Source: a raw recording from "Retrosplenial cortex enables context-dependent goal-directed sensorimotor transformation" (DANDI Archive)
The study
Thirsty head-fixed mice learn to lick for water within 1 s of a 3 ms whisker deflection, but only during one of two background noises, which alternate every 20 trials. Licking after a tone is always rewarded. The authors ask how context changes cortical activity flow from sensation to movement.

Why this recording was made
It is one of many task sessions; nobody chose it for what it shows. Awake mouse RD039, left dorsal cortex, widefield through the cleared skull. GCaMP6f in layer 2/3 excitatory neurons (line inferred): brighter means more population calcium, but blood volume and movement also alter brightness. One dF/F panel, -3.4% (black) to +6.2% (white), each pixel's 25th percentile subtracted; no haemodynamic, motion or bleaching correction. Anterior right, lateral up, midline along the bottom; top right corner is outside the brain. Approximate positions (x, y %): whisker S1 (36,42), whisker S2 (34,26), tongue/jaw M1 (74,52), whisker M1/M2 (70,81), retrosplenial (43,90). 200 frames, 0.15 s each (15 raw frames averaged); pixels 27.8 µm; single cells unresolved. Events: 2.9 s whisker deflection, pink noise (rewarded), first lick ~3.3 s, water; 13.0 s no-stimulus trial, no lick response; 22.9 s whisker deflection, brown noise (unrewarded), no lick response. Other movements are unlisted.

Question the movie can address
Does brightness change around these events or at other times, and if so where and when?

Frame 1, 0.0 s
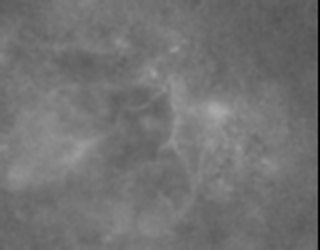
The movie follows layer 2/3 excitatory neurons across the left dorsal cortex of an awake, thirsty mouse. GCaMP6f brightens as calcium enters spiking cells, so each patch pools many neurons and their processes. From other work, a whisker deflection reaches whisker S1 through brainstem and thalamus, then spreads to S2 and whisker motor cortex; licking engages tongue/jaw motor cortex, and movement in general raises activity widely. The experiment asks whether the same deflection travels differently when the background noise says it will pay. Here a rewarded deflection, a no-stimulus trial and an unrewarded deflection can be compared, once each.

Before any listed event, the cortex is near its low baseline but not silent. Whisker S1 and the cortex just anterior and medial to it are slightly dimmer than their surroundings, while modest activity probably occupies a patch just posterolateral to the tongue/jaw M1 marker and a diagonal band in posterior cortex. One frame cannot say whether these are rising or fading, or whether small movements drive them. The thin branching lines follow surface vessels, whose contrast more likely reflects blood volume or slight brain motion than neuronal firing, a warning for reading weak changes later.

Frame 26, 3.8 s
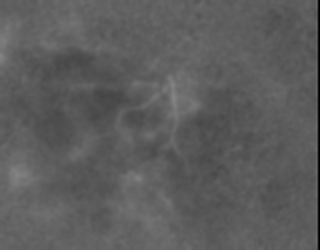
Layer 2/3 populations fire briefly in turn before the stimulus. An orofacial population between the tongue/jaw S1 and M1 markers peaks at 0.3 s; by 0.6 s neurons just anterior to whisker S1 and around whisker M1/M2 are active together, and all fall back by 1.2 s. Spontaneous coactivation or an unlisted movement is likely. The orofacial population returns from 2.5 s and spreads over tongue/jaw S1 at 2.9 s.

As the rewarded deflection arrives, that orofacial activity falls by about 2% within one 0.15 s frame and stays low. In experts trained to delay licking, whisker deflection briefly suppresses tongue/jaw S1 and M1 (PMC8285666), so suppression is possible, but the same population also switched off unprompted at 0.6 s. Whisker S1 and S2 rise only about 0.4% from 3.0 to 3.3 s, as part of a diffuse rise across S1 with no focus at the whisker S1 marker. A brief response may be diluted by averaging.

By 3.8 s, about half a second after the first lick, most of the cortex is dimmer, including tongue/jaw M1. Weaker firing is possible, but added blood absorption or brain motion could mask activity, so licking cannot be said to have quieted these neurons.

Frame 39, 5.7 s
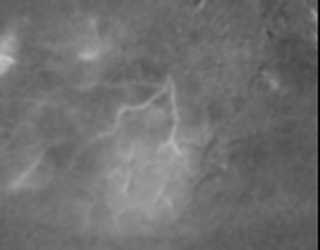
Layer 2/3 neurons just anterior and slightly lateral to whisker S1 fire in a focal burst about one second after the first lick. They begin to brighten at 4.1 s, stand out strongly at 4.3 s and are back near baseline by 4.8 s, with a weaker return at 5.1 s. The diffuse glow crosses vessel boundaries, so much of it is probably neuronal calcium. In the mouse body map this site lies near the mouth and nose area of S1, so drinking or facial contact may be driving it, although licks here are not listed. Tongue/jaw M1 shows no matching rise.

Posterior cortex, probably including visual areas, dims from 4.3 to 5.4 s; reduced firing or increased blood volume could explain this.

At 5.7 s a broad medial population between the whisker M1/M2 and retrosplenial markers brightens, near the expected trunk and limb cortex. Sharpened vessels and paired light-dark edges anteriorly suggest a body movement that also shifted the brain, so this rise mixes activity with motion.

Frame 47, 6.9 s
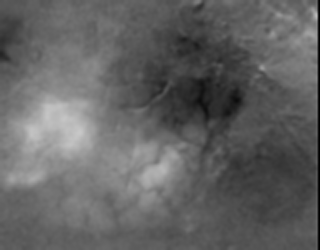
Layer 2/3 neurons in two separate regions brighten with no listed event, so unlisted movement or a change in behavioural state is the likely driver. The medial population, probably trunk or limb cortex, is broad at 5.8 s, condenses by 6.3 s into a focus that lasts through 6.8 s, then dims and breaks up at 6.9 s. A posterior population, probably visual cortex, rises modestly from 5.8 s, weakens by 6.8 s, then jumps within one 0.15 s frame. That jump is faster than blood flow usually changes, and its diffuse shape suggests synchronous firing.

Meanwhile orofacial cortex around the tongue/jaw S1 marker darkens from 6.5 s, and a branching vessel turns dark within it. The darkening is centred anterior to the site of the 4.3 s burst and comes more than 2 s after it, so blood inflow following the broad 5.7–5.8 s activation is a likelier contributor. However, the light-dark edges near the cortical margin reverse between 6.3 and 6.6 s, which points to brain displacement too, so reduced firing cannot be inferred. Whisker S1 shows no clear burst of its own.

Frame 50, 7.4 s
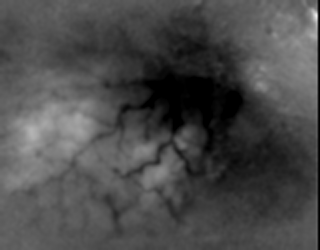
Blood supply now dominates the signal: a branching tree of surface vessels, probably middle cerebral artery branches, darkens steadily, as expected if dilating arteries hold more haemoglobin and absorb more light. The branch near tongue/jaw S1, already dark at 6.9 s, leads; the medial branches are clearly dark by 7.0 s, and the trunk anterior to whisker S1 and the branch beside it are dark by 7.2 s. Finer posterior branches stand out by 7.4 s. A calcium-insensitive GFP recording in this dataset shows similar dark vessel trees, so calcium is not needed to produce them. The light-dark edges anteriorly weaken by about half without disappearing, so displacement contributes but does not track the deepening tree. The dilation probably follows the activity or arousal of the preceding seconds; in awake mice, limb-area arteries begin to dilate about 0.6 s after locomotion starts (PMC7556878). Surrounding cortex, including tongue/jaw M1, also darkens, so reduced firing there cannot be inferred.

Posterior neurons, probably visual, stay active through 7.0 s, then dim gradually as firing wanes, blood absorption grows, or both. The medial population persists between dark vessels, so its earlier "break-up" was at least partly vessels crossing it.

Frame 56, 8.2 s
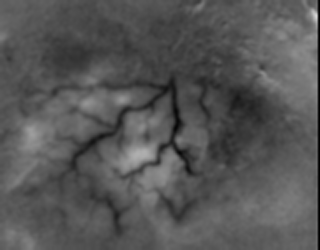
Blood-related darkening peaks and then partly reverses, after which neurons in and near whisker S1 become active. Until 7.7 s the dark zone anterior and lateral to whisker S1 deepens, then it clears largely by 8.0 s, leaving a sharp, still-dark arterial tree. Persisting dark arteries fit continued dilation. The tissue between them recovers within about 0.3 s, fast for blood drainage, and the light-dark edges anteriorly, strong from 7.5 to 7.8 s, fade at 8.0 s in step with it, so brain displacement or defocus probably added to the darkness.

From 8.1 s, two small foci flanking the whisker S1 marker brighten between vessels, and by 8.2 s a stronger one appears medially and slightly anterior, near limb or trunk cortex. No deflection is listed, so spontaneous whisking or body movement may drive local firing, though tissue recovery also contributes. Anterior edges return at 8.2 s, when cortex around tongue/jaw M1 dims again slightly, so that dimming need not mean less firing.

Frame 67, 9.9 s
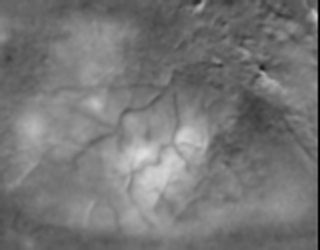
Layer 2/3 neurons in probable limb, trunk and visual cortex become active in turn, with no listed event, so unlisted body movement or arousal is the likely driver. A focus anteromedial to whisker S1, probably forelimb cortex, brightens at 8.9 s, when the anterior light-dark edges are weak, favouring neuronal calcium over displacement. Posterior, probably visual, neurons intensify through 9.0 s and peak around 9.2–9.3 s, as a band near retrosplenial cortex rises and the forelimb focus fades.

By 9.6 s these populations dim, through lower firing, blood absorption or both. At 9.9 s the medial and forelimb foci strengthen sharply, and a broad area posterolateral to whisker S1 brightens. Strong anterior edges return in that same frame, so displacement contributes, but these discrete foci, already present earlier, suggest that local firing contributes too.

The arteries lose contrast against the tissue smoothly, by more than half between 8.3 and 9.9 s, as expected of slowly receding dilation. The sudden darkening at 9.4 s and brightening at 9.9 s affect vessels and tissue together, so they do not require arteries to change diameter that fast.

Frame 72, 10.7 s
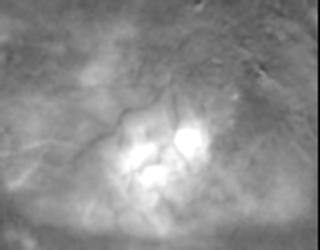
Layer 2/3 neurons in probable forelimb, hindlimb and trunk cortex fire together in the strongest burst so far, more than 2 s before the next listed trial, so an unlisted limb or body movement is the likely driver. The forelimb population holds through 10.2 s while the hindlimb and trunk ones weaken; all are lower at 10.4 s. They recover at 10.5 s while the anterior light-dark edges are nearly absent, then surge within one frame into three foci at the display limit by 10.7 s. Their true peaks and relative strengths are therefore hidden. Edges return only weakly, and the foci keep their earlier places, so local calcium probably dominates; the milder brightening elsewhere may include motion, less blood absorption or broad arousal. A band along the midline near retrosplenial cortex also rises at 10.0–10.2 s, fades, and returns with the surge.

Two smaller populations posterior to the whisker S1 and S2 markers brighten at 10.1 s and fade by 10.4 s, perhaps with spontaneous whisker movement. Tongue/jaw M1 shows no comparable burst.

The arteries keep a steady, moderate dark contrast through 10.5 s without strong anterior edges, so residual dilation still takes some light from this signal.

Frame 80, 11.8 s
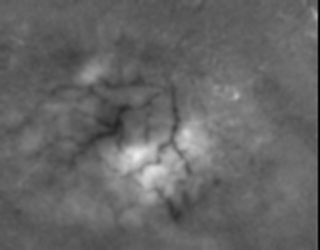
Layer 2/3 neurons in probable limb and trunk cortex sustain their burst, and posterior populations and others near whisker S1 and S2 join it, most likely during an unlisted body and whisker movement. By 10.8 s light-dark edges are strong anteriorly, so the brain has shifted. Probable visual cortex crests at 10.9 s, and the focus posterior to the whisker S1 marker is at or near the display limit through 11.1 s. Both dim but persist at 11.3 s, when those edges have nearly gone, and the focus nearer S2 stays bright through 11.5 s. The medial foci meanwhile merge into one saturated patch, so neuronal calcium probably dominates these areas.

Between 11.4 and 11.7 s brightness falls widely, in keeping with waning firing and GCaMP6f's quick decay, yet three weaker medial foci remain at 11.8 s. The arterial tree gains dark contrast progressively from 11.5 s, over several frames and with few anterior edges. That gradual onset, about a second after the burst began, fits renewed dilation better than the brain settling back into place, although the abrupt overall dimming at 11.8 s could include either. The tongue/jaw M1 region still shows no clear burst.

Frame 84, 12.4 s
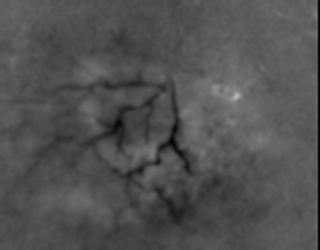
The limb and trunk burst ends, and layer 2/3 populations switch off one after another rather than together. The probable hindlimb focus weakens first, by 12.0 s, while the probable forelimb focus strengthens until 12.2 s and then drops sharply within one frame. That staggering suggests local firing that changes as a movement finishes, since a uniform shift in brightness would affect all the foci alike. The forelimb drop is about as fast as GCaMP6f can decay, so firing there probably stopped abruptly. The trunk focus and the one near S2 fade more gradually and are nearly gone by 12.4 s.

Meanwhile the arterial tree keeps its shape and darkens, most strongly in the branches crossing the formerly active medial cortex. With little edge contrast anteriorly, this supports dilation following the burst. The extra blood probably deepens the tissue dimming too, so the cortex approaches the no-stimulus trial with a depressed optical baseline that need not mean suppressed firing.

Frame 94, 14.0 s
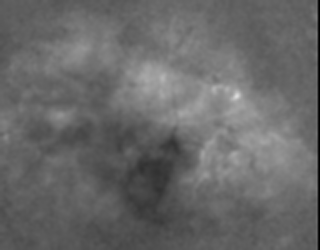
The blood response to the limb and trunk burst peaks and drains across the no-stimulus trial. The arterial tree darkens to the display floor by 12.8 s, stays very dark through 13.2 s, then pales steadily and has nearly vanished by 14.0 s. This course over more than a second, about 2 s after the burst began, fits dilation and recovery better than brain displacement. Posterior, probably visual, cortex darkens diffusely with it, deepest at 13.2 s, and recovers by 14.0 s; smaller vessels may have filled there, but reduced firing could add. Formerly active medial cortex stays dark longest, as expected from local blood supply or a post-burst lull.

At 13.0–13.2 s, around the no-stimulus trial, a population in the expected auditory fields brightens by more than 1% within one frame, while whisker S1 shows no burst. Since no deflection or tone is listed, sound in the rig or spontaneous firing may drive it. Cortex anterolateral to whisker S1, near the mouth and nose area active at 4.3 s, brightens gradually from 13.3 s with tongue/jaw S1, and tongue/jaw M1 rises more weakly. Facial movement without licking may drive firing there, although clearing blood contributes. Fine anterior texture is already strong and changes little, so displacement explains less of this rise.

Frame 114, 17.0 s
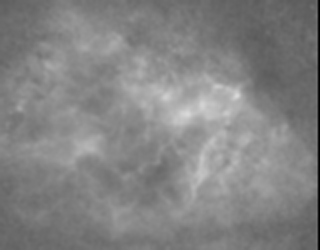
Layer 2/3 neurons in probable mouth and nose cortex, anterolateral to whisker S1, fire in at least two bouts with no listed event, so repeated unlisted facial movements are a plausible driver. Their diffuse focus is strongest from 14.1 to 14.4 s, is gone by 15.0 s, flickers at 15.3 s, returns at 15.8 s and weakens by 16.5 s. Cortex around tongue/jaw M1 also brightens by 14.4 s; fine edge contrast there is strong but steady, so displacement is an unlikely cause of the rise.

An artery branch beside the focus darkens at 15.0–15.5 s, about a second after the first bout, as local dilation would predict. It is still dark when the focus returns, so the second bout is not simply blood clearing.

A probable visual population, posteromedial to whisker S1, strengthens from 15.6 s and persists. By 17.0 s the strongest activity lies farther anterior, around tongue/jaw S1 and toward tongue/jaw M1, while cortex brightens widely, perhaps with arousal. The medial darkness left by the limb and trunk burst lifts only gradually, consistent with slow blood or firing recovery.

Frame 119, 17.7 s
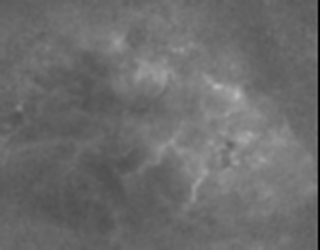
Layer 2/3 activity around tongue/jaw S1 falls by more than half within about 0.3 s after 17.0 s, while mouth and nose cortex fades more slowly, over about 0.6 s, much as a facial movement ending would produce. A separate population beside the retrosplenial marker brightens at 17.1 s, peaks at 17.2 s and has nearly gone by 17.6 s. Retrosplenial neurons probably fired briefly on their own, since most other cortex was dimming, though the trigger is unknown. A smaller focus anterior to whisker S2 stands out at 17.6 s and weakens at 17.7 s; a dark curved vessel edge along it makes a pure calcium reading less secure.

Posterior and medial cortex, including the probable visual population, then dims sharply at 17.7 s. Arterial branches crossing medial cortex stay slightly paler than the tissue, suggesting they have narrowed from their earlier dilation. Fresh arterial dilation is therefore an unlikely cause; waning firing fits better, and anterior edge contrast does not change enough to implicate brain displacement.

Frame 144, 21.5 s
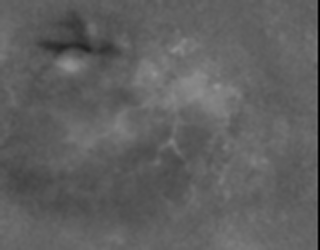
Orofacial and then auditory cortex fire in this interval with no listed event. Layer 2/3 neurons in mouth and nose cortex burst sharply within one 0.15 s frame at 17.8 s. Activity then shifts anteriorly, peaking around tongue/jaw S1 at 18.4–18.6 s and reaching tongue/jaw M1, and has faded there by 19.5 s. Mouth and nose cortex brightens again at 19.2 s and for one frame at 20.7 s, so repeated facial movements are likely.

At 19.5 s two populations posterolateral to whisker S1 and beyond whisker S2 reach or approach the display limit; they begin to rise at 19.3 s and fade by 20.2–20.4 s. They flank the expected auditory site. The noise is pink at 2.9 s and brown at 22.9 s, so a switch must fall between them, but its time is not given. A switch is therefore a plausible trigger rather than an established one; another sound or spontaneous firing could do the same. A milder posterior and medial rise may reflect arousal.

A branching vessel darkens across the auditory region from 20.4 s, about a second after the burst, and is darkest near 21.1 s, as expected from delayed dilation. A small focus beside it persists, perhaps continued response to sound.

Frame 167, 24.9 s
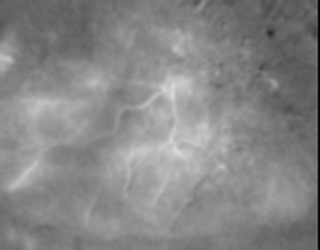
The unrewarded deflection is probably followed by a sensory response: at 23.1 s, about 0.2 s after it, layer 2/3 neurons at the whisker S1 marker form a compact focus, with a weaker strip toward S2. In another session of this mouse, a deflection brightens the same spot after a similar delay, which supports an evoked response. It has largely faded by 23.4 s; a smaller focus beside S1 remains to 23.7 s and is gone by 24.0 s. Whisker M1/M2 and tongue/jaw M1 show no comparable rise, in keeping with no lick.

The link is still not secure, because S1 was already restless. Tongue/jaw S1 bursts at 21.6 s, cortex just anteromedial to the whisker S1 marker brightens in one frame at 22.3 s, a larger burst covers face cortex and reaches S2 at 22.6 s, and tongue/jaw S1 brightens again at about 22.9 s, then drops as whisker S1 rises. Spontaneous facial or whisker movement could link these. One trial of each type cannot separate context from this prior state.

Mouth and nose cortex flickers at 23.9 s. At 24.3 s a small far-lateral population and frontal cortex brighten separately. By 24.9 s most of cortex brightens, probably with movement or arousal, although stronger anterior edges show brain displacement contributing. Arteries stay paler than tissue throughout, suggesting they are narrower than at baseline.

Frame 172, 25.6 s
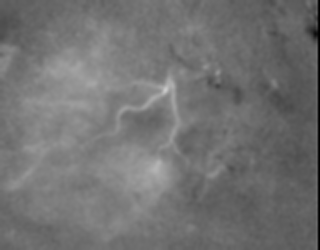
The broad activation ends within about 0.3 s, and a small population in probable hindlimb or trunk cortex then fires on its own. Layer 2/3 activity crests at 25.1 s, including a focus just posterior to the whisker S1 and S2 markers and a patch in frontal cortex, then falls almost everywhere by 25.4 s. Fine anterior edge contrast weakens over the same interval, so the brain settling back into place probably explains part of the drop, along with waning firing as a movement or arousal episode ends. Posterior cortex stays modestly active, with a diffuse glow near the auditory fields at 25.5 s.

At 25.6 s the new focus appears within one frame, medial and anterior to whisker S1, while the anterior edges barely change, which favours local calcium, perhaps from a small limb or trunk movement. The main arteries remain paler than tissue, but their medial branches fade toward tissue level, possibly as they begin to refill after the broad activation.

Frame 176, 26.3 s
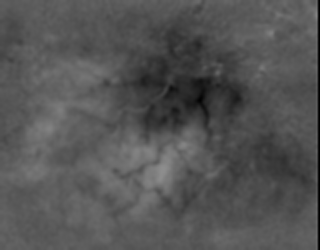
Layer 2/3 neurons in probable hindlimb or trunk cortex finish a brief burst as blood returns to the cortex around it. The focus that appeared at 25.6 s peaks at 25.8 s, dims from 25.9 s and is modest by 26.3 s, as expected when firing stops and calcium clears. Posterior populations also fade, leaving a weak glow behind whisker S1.

Arteries refill in sequence: the branch near tongue/jaw S1 darkens first, from 25.8 s, the medial branches follow at 25.9–26.1 s, and the trunk and posterior branch turn only at about 26.3 s. The same order appeared at 6.9–7.2 s, as a shared vascular supply would give. It begins about a second after the broad activation near 25 s, so delayed dilation is likely. A faint reversed light-dark edge pattern appears anteriorly at 25.8 s and then stays nearly constant, so displacement accompanies the change but cannot explain the deepening darkness. Orofacial cortex darkens with the vessels, so its dimming probably reflects blood absorption and cannot establish reduced firing. Whisker S1 shows no new burst.

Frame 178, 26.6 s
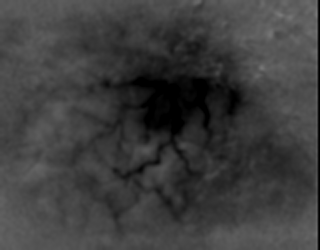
Arterial dilation now overtakes the calcium signal. The branch just anterior to whisker S1 is the last to switch, still paler than tissue at 26.3 s, fading by 26.4 s and partly dark by 26.6 s. That reversal supports the idea that these arteries had narrowed and are now refilling. Both medial branches crossing the recent hindlimb or trunk burst also darken step by step, and finer branches emerge around whisker S1. In other work, active neurons, astrocytes and interneurons relax arterial muscle, and endothelium carries the dilation upstream, which could recruit the whole tree about 1.5 s after the broad activation. Anterior edges do not strengthen, so displacement is a weaker explanation.

Mouth and nose cortex falls to the display floor, hiding its true minimum, while the far posterior and medial margins change much less, which argues against uniform dimming. The hindlimb or trunk focus fades further, through calcium clearance and blood absorption together, so any continuing activity there could be masked.

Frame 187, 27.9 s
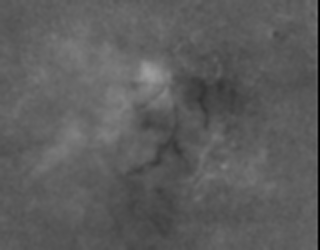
The blood response to the broad activation near 25 s peaks and recedes, and local layer 2/3 firing becomes readable again. Mouth and nose cortex and the arteries feeding it are darkest at 26.7–27.0 s, almost 2 s after that activation, then the posterior branches pale first. By 27.9 s only the medial fork and one anterior branch stay clearly dark. This course fits arterial dilation and recovery, but widespread one-frame steps, darkening by 26.7 s and brightening between 27.3 and 27.4 s, look too abrupt for vessel diameter alone. Changing firing or slight displacement probably contributes.

At 27.0 s a population posterior to whisker S2, near the auditory fields, brightens and is gone by 27.3 s. That brevity while nearby cortex was dark suggests local firing, perhaps to sound. At 27.9 s another focus appears between whisker S2 and mouth and nose cortex, brighter than its surroundings, so clearing blood alone cannot explain it; spontaneous facial movement is plausible. A diagonal posterior band, probably visual, also strengthens modestly from 27.4 s.

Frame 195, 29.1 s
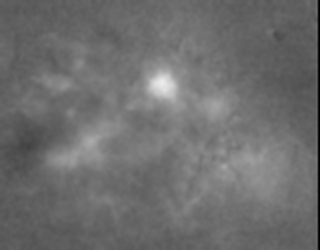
Layer 2/3 neurons in probable mouth and nose cortex fire a compact burst as frontal motor cortex becomes active, with no listed event. The face population is weak and diffuse until 28.7 s, jumps by 28.9 s and strengthens further at 29.1 s. It lies slightly anteromedial to the 27.9 s focus, which had faded by 28.1 s, so a neighbouring part of the face map probably fired this time. A broad frontal population, anterior to the tongue/jaw and whisker motor markers, rises gently from 28.4 s and peaks at 28.9 s. That earlier start would fit motor preparation followed by facial feedback, but arousal could raise both.

The arteries lose their dark contrast by 28.4 s as dilation recedes, before the burst, so clearing blood cannot explain its sudden rise.

A posterior band, probably visual, strengthens and narrows by 28.9 s while cortex lateral and posterior to it dims abruptly, more likely from falling activity or displacement than from slow blood filling.

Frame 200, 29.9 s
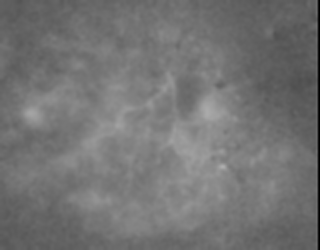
Layer 2/3 activity passes from probable mouth and nose cortex to an orofacial population between the tongue/jaw S1 and M1 markers, closer to S1, perhaps as an unlisted facial movement progresses. The face burst collapses by 29.3 s, while the second population, already weakly active at 29.1 s, peaks. Neighbouring parts of the face map may simply follow successive phases of one movement; spread through local or S1–M1 connections is possible but not shown. That population fades by 29.7 s and fires again at 29.9 s. Frontal activity wanes.

The posterior band spreads and fades. A compact far-posterior focus, probably visual, emerges at 29.7–29.9 s as a patch near retrosplenial cortex rises modestly; arousal may link them.

Arteries become paler than tissue from 29.4 s, suggesting narrowing, though dimming between the branches adds contrast. Dilation following the face burst has not appeared by the end, about 0.8 s later. Strong activity without listed events therefore limits what these three single trials can say about context.

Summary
Layer 2/3 neurons fire in shifting regional bursts across the left cortex, and GCaMP6f reports their pooled calcium. Blood absorbs light, so arterial dilation and brain movement alter the same signal. Tongue/jaw S1 is active at 2.9 s and falls within one frame as the rewarded deflection arrives; most cortex dims by 3.8 s, and probable mouth and nose cortex fires at 4.3 s. Arteries darken from 6.8 to 8.2 s. The strongest burst, in probable limb and trunk cortex, runs from 9.9 to 12.4 s without a listed event. Arteries reach the display floor by 12.8 s and clear by 14.0 s, leaving medial cortex dark. Auditory fields brighten modestly at 13.0 s and strongly at 19.5 s. Orofacial cortex fires repeatedly at 14.1–19.4 s and at 20.7–22.9 s. The unrewarded deflection (22.9 s) is followed by a whisker S1 focus at 23.1 s. Broad activation crests at 25.1 s, a hindlimb or trunk focus at 25.8 s, and arteries darken until about 27.1 s. Face cortex fires at 29.1 s, then a population near tongue/jaw S1 at 29.3 s and again at 29.9 s.

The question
Partly. Brightness clearly changes, but its largest changes are not tied to listed events. After the rewarded deflection, whisker S1 and S2 rise only about 0.4%, diffusely, while tongue/jaw S1 drops by about 2%; tongue/jaw M1 is dim by 3.8 s. The no-stimulus trial (13.0 s) falls within blood recovery; auditory fields brighten at that time and face cortex from 13.3 s. After the unrewarded deflection, a compact focus appears at the whisker S1 marker at 23.1 s without a motor rise, where and when another session of this mouse shows an evoked response, but S1 and face cortex were already bursting from 22.3 s. Limb and trunk cortex at 10.7–11.8 s and broad cortex at 25.1 s brighten more strongly between trials. One trial of each type, without blood or motion correction, cannot show a context effect.

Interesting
1. Arteries are paler than tissue until about 6.6 s, dark at 6.9–14 s, pale again by 17–25.6 s and dark at 26–28 s. Twice the branch near tongue/jaw S1 darkens first, then medial branches, then the trunk beside whisker S1. A GFP recording in this dataset shows similar vessel trees. I am fairly confident of dilation but less so of narrowing, because the baseline is a percentile and tissue changes too. Reflectance imaging or calcium-independent excitation, with measured vessel diameters, would test it.

2. Two foci flanking the expected auditory site fire at 19.5 s. They could mark the switch from pink to brown noise, which must fall between 2.9 and 22.9 s. My confidence is low to moderate: the switch time is unknown and a smaller auditory rise at 13.0 s has no listed sound. Align many sessions to logged switches and map auditory cortex with tones.

3. The same orofacial patch between the tongue/jaw S1 and M1 markers is active at 0.3, 2.9, 17.0, 18.4, 21.6, 22.9, 29.3 and 29.9 s, several times just before or after neighbouring face cortex. It may be face-map cortex engaged in successive phases of facial movement. The recurrence is clear, the function a guess; its fall at both deflections could be suppression or coincidence. Facial video, whisker and jaw tracking, and many aligned trials would test it.

